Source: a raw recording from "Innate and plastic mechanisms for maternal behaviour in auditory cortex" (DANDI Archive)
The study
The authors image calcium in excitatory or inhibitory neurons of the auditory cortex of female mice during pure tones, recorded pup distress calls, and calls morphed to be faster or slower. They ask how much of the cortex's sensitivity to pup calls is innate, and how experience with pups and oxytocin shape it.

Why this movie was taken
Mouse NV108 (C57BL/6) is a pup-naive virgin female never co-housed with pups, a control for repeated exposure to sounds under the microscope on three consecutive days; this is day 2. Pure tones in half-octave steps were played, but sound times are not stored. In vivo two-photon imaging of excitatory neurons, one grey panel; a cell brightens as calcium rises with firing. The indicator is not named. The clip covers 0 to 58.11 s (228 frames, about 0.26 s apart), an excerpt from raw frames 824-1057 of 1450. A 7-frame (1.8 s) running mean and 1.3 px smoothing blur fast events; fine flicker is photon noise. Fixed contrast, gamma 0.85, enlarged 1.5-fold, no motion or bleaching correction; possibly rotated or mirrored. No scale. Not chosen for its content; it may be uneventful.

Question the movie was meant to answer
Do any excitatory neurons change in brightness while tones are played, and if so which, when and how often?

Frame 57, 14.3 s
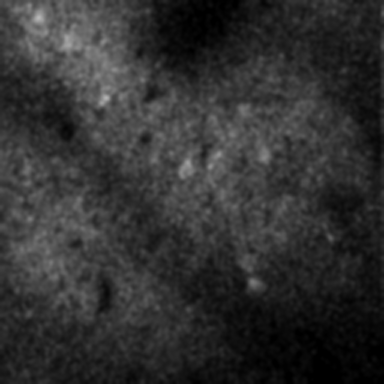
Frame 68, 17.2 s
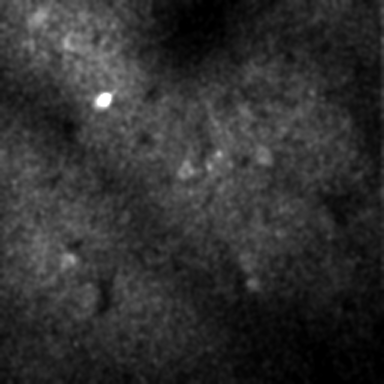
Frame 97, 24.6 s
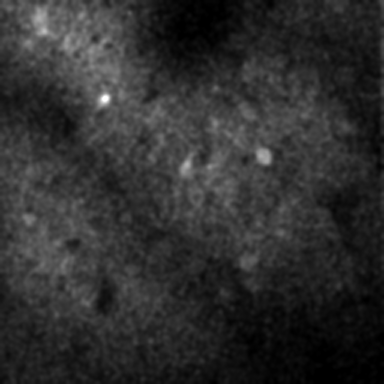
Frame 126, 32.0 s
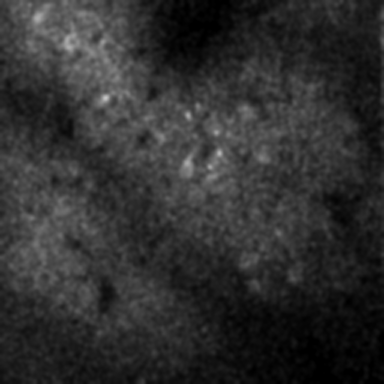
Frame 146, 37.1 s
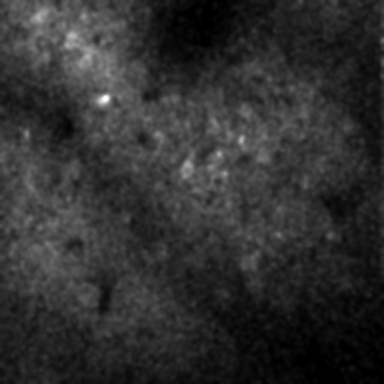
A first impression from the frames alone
Recurrent hotspot on the central neuron's apparent dendrite while its soma stays flat. Seen: at 4.6-4.9 s the central soma fills with calcium together with a curved process to its right. The two puncta seen later lie at the bend and distal end of that same process. The distal punctum brightens at about 14.8-17 s, 31.5-32 s, 34.8-37 s and 41.5-43.5 s, with no clear somatic transient. Inference: the notes gave these puncta to another cell, but their place on a process already seen to fill with this soma makes local dendritic calcium (NMDA spikes or clustered synaptic input that fails to fire the cell) a real alternative. If so, the cell would be receiving repeated input below spike threshold while looking silent in a soma-only analysis. A crossing axon or dendrite, or the dendrite of the ring-shaped soma just below the punctum, could look the same.

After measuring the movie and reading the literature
Flickering dot may not be the cell's branch
A tiny spot beside one brain cell flashed four times while the cell body showed no detectable change, but in a second recording from the same mouse the spot sits on the edge of a different, constantly bright object, so it cannot be assigned to that cell and probably is not its branch.

What cannot be tested comes first: there is no depth stack, sparse label or stimulus timing, so the owner and cause of the punctum remain inference.

A neuron near the centre of the field fires once, at about 4.6 s, and fills two short processes. The first reader saw two dots to its right, placed them on the right-hand process, and asked whether later flashes of the outer dot were local dendritic events in a silent cell.

The flashes are real: 4 of 4 claimed events, at 15.6, 31.7, 36.1 and 42.5 s, at one spot. The cell body shows no rise above about 29 units, a tenth of its own event. The inner dot does not share the flashes.

Ownership is the weak step. When the soma fires, the stub fills clearly, but the inner dot, the gap and the outer dot gain no more than many quiet windows do. This test has limited power: filling weaker than about half the stub's would be missed. Some evidence goes the other way. Frame 19 shows a faint link, and the outer dot is brighter during the soma event than just after it, beyond the quiet limit. It was, however, already raised before the soma fired.

A second recording from the same mouse and day offers another owner. There the gap is filled by a steadily bright, soma-sized body. In 1 of 1 testable movie the flickering dot recurs, on that body's upper end, 2.2 px from its place in the main movie, again without a consistent change in the central soma. That the body is out of focus in the main movie is inferred. Its brightness follows the dot only weakly (correlation 0.24), so it is not shown to own the dot either. Small isolated transient dots are common in this mouse, 31 and 46 against 4 and 2 in a sign-inverted control, but only 11 against 6 in the other mouse.

Processing matters. The two-dimensional section can make unrelated structures look continuous; the 1.8 s mean and smoothing widen events and blur neighbours together; the excerpt contains a single large soma event, so the filling test rests on one event. These could produce the apparent process, but not the flashes.

Nearest known: local dendritic and spine events in single filled auditory-cortex neurons (PMC5928246). PMC6974354 warns that overlapping neurites mimic such events. The source paper could not be opened.

Verdict: a real recurrent hotspot, one punctum in one mouse. Local dendritic input to this neuron is possible (20%) but not supported.

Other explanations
Probabilities sum to about 100%; all are judgements.
1. Unrelated bouton, spine or crossing neurite: 50%. For: point-like, and such puncta are common: 31, 46 and 11 small transient puncta in the main movie, rec_15980690 and rec_15980656, against 4, 2 and 6 with the sign inverted. So they exceed the control clearly in 2 of 3 movies (both this mouse), weakly in the third. Three nearby puncta have their own timing, though one, P3, is raised near two of the four P2 events (correlation 0.26). Against: no axon or spine is resolved.
2. Local event in, or tip of, the second bright object: 23%. For: it adjoins its upper end. Against: tip-body correlation 0.24, body +16 +/- 9 at tip peaks, which spill-over could give; the body may not be a healthy neuron.
3. Local calcium event on the central neuron's own process: 20%. For: P2 near the line of the process, soma and stub without detectable change, faint link in frame 19, and P2 above its 7-12 s level during the soma event. Against: no significant increment at P1, the segment or P2, and another object in the gap.
4. Ring-shaped soma's dendrite: 4%. The ring fires near 1 of 4 P2 events only.
5. Motion, noise or frame artefact: under 3%.

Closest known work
Nearest: PMC5928246 (opened in passages), mouse auditory cortex in vivo, single layer 2/3 neurons filled by electroporation, with local dendritic transients and single-spine events. Same: small local calcium events in this cortex. Differs: the owner is known there and not here.
PMC6974354 (opened in passages): sparse V1 layer 5; 1.4% of tuft events lack a somatic event; warns that other labelled neurites and small regions mimic local dendritic events. Same inference problem; different area and cell type.
PMC6664352 (opened in passages): review; boutons give their own transients.
PMC9233502 (abstract only): tuft and basal dendrites in auditory cortex.
Left as new: only the recurrence of one unowned hotspot in two recordings of one mouse on one day.

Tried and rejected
Drift as cause. Ring cell as owner. P2 and P3 as one neurite: not convincing. Small somatic transient: none above 29 units. My first null for P2 included P2's own events and was too wide; replaced by quiet-only windows. An earlier run of these checks returned no output and was split into checks. My earlier 1.7 px offset becomes 2.2 px when registration ignores the bright body. Tone locking: not testable.

